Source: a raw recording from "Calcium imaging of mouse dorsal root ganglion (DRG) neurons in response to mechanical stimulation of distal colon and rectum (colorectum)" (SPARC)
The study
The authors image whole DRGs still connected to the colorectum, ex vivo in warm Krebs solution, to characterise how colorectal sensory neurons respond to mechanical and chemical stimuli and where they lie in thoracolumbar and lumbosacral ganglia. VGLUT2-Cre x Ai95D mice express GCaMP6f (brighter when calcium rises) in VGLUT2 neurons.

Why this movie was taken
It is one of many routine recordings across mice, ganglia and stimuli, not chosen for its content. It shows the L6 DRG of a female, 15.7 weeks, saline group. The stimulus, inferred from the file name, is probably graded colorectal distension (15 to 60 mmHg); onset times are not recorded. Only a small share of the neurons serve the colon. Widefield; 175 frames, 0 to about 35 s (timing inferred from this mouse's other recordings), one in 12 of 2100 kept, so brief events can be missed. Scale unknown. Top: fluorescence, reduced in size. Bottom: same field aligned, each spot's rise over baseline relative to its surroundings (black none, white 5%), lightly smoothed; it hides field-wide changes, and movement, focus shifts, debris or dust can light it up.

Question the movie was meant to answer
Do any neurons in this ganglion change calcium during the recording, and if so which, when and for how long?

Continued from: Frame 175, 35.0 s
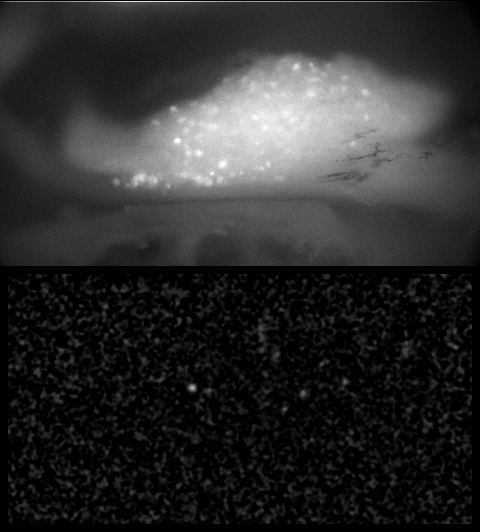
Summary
The L6 ganglion holds sensory somata whose spikes, arriving from peripheral endings or arising locally, admit calcium and brighten GCaMP6f, and pumps and buffers then return the cell to rest. Throughout 0 to 35 s most VGLUT2 neurons stayed quiet, while about a dozen at fixed sites probably fired repeatedly, from sub-second flashes to episodes of several seconds. The ganglion was displaced four times, at about 5.4 to 10.5, 12.0 to 16.9, 18.4 to 23.5 and 24.9 to 30.1 s, slightly at first and most in the last. These match the four 5 s distension steps (15 to 60 mmHg) used in this preparation (PMC6513768), so they probably mark the stimulus. One upper-margin neuron was silent through the first displacement, climbed at the onset of the next three and was strongest in the last (about 25 to 28.8 s). Its upper mid-ganglion neighbour fired from 0 to 6 s, then gave one brief transient at each of those three onsets. Most other cells followed their own schedules. The crescents from 25 to 30 s are probably unmasked dust.

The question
Yes, some neurons change calcium, by a few percent. The clearest is the upper-margin neuron: 12.1 to about 17.5 s, 18.5 to 20 s, near 21.5 s and 25 to 28.8 s, all in one cell. Its neighbour was raised from 0 to 6 s, then for about a second near 12.3, 18.9 and 25.3 s. Others include a marginal cell (0 and 2.6 s), a near-marginal cell (0 to 9 s), a deeper cell (repeatedly, longest about 18 to 21 s), one between the upper margin and the melanocytes (from about 9 s to the end) and a lower mid-ganglion cell (28.4 s to the end, with a dip near 30.2 s). Cells beside the crescents are less secure after 25 s. Since pressures are not recorded, which neurons serve the colon is probable for the pair and open for the rest.

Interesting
1. The upper pair may be a slowly and a rapidly adapting distension afferent side by side. Another distension recording of this ganglion shows the same displacement times and both cells rising again at the last three onsets, the longer-responding one only weakly. In this movie their rises were 1.1 to 4.5%, against about 0.4% or less in nearly all of 40 static bright somata. Two fluid-flow recordings lack the stepped displacements, and the pair shows no consistent rise at those times, although both cells sometimes fire there. Confidence is moderate. A logged pressure trace and repeated steps in random order would test it.

2. Much of the activity is probably ongoing firing. Many of the same sites light up during fluid flow, and several fire before the first displacement or after the last. Injury from dissection could promote this. Confidence is fairly high that it is not tied to distension steps, low on the cause. Unstimulated full-rate recordings, and lidocaine or tetrodotoxin on the nerve, would test it.

3. The broad rise in the tapered end (6 to 12 s, again 13 to 16 s) is probably a deep neuron. In a recording focused at another depth, where that end is sharper, a rise at nearly the same place shrinks to about two thirds of the width and becomes soma-sized. Here it was nearly absent during the largest displacement, which argues against movement. Confidence is fairly high for a neuron, low for what drives it. Confocal imaging with a calcium-independent label would test it.

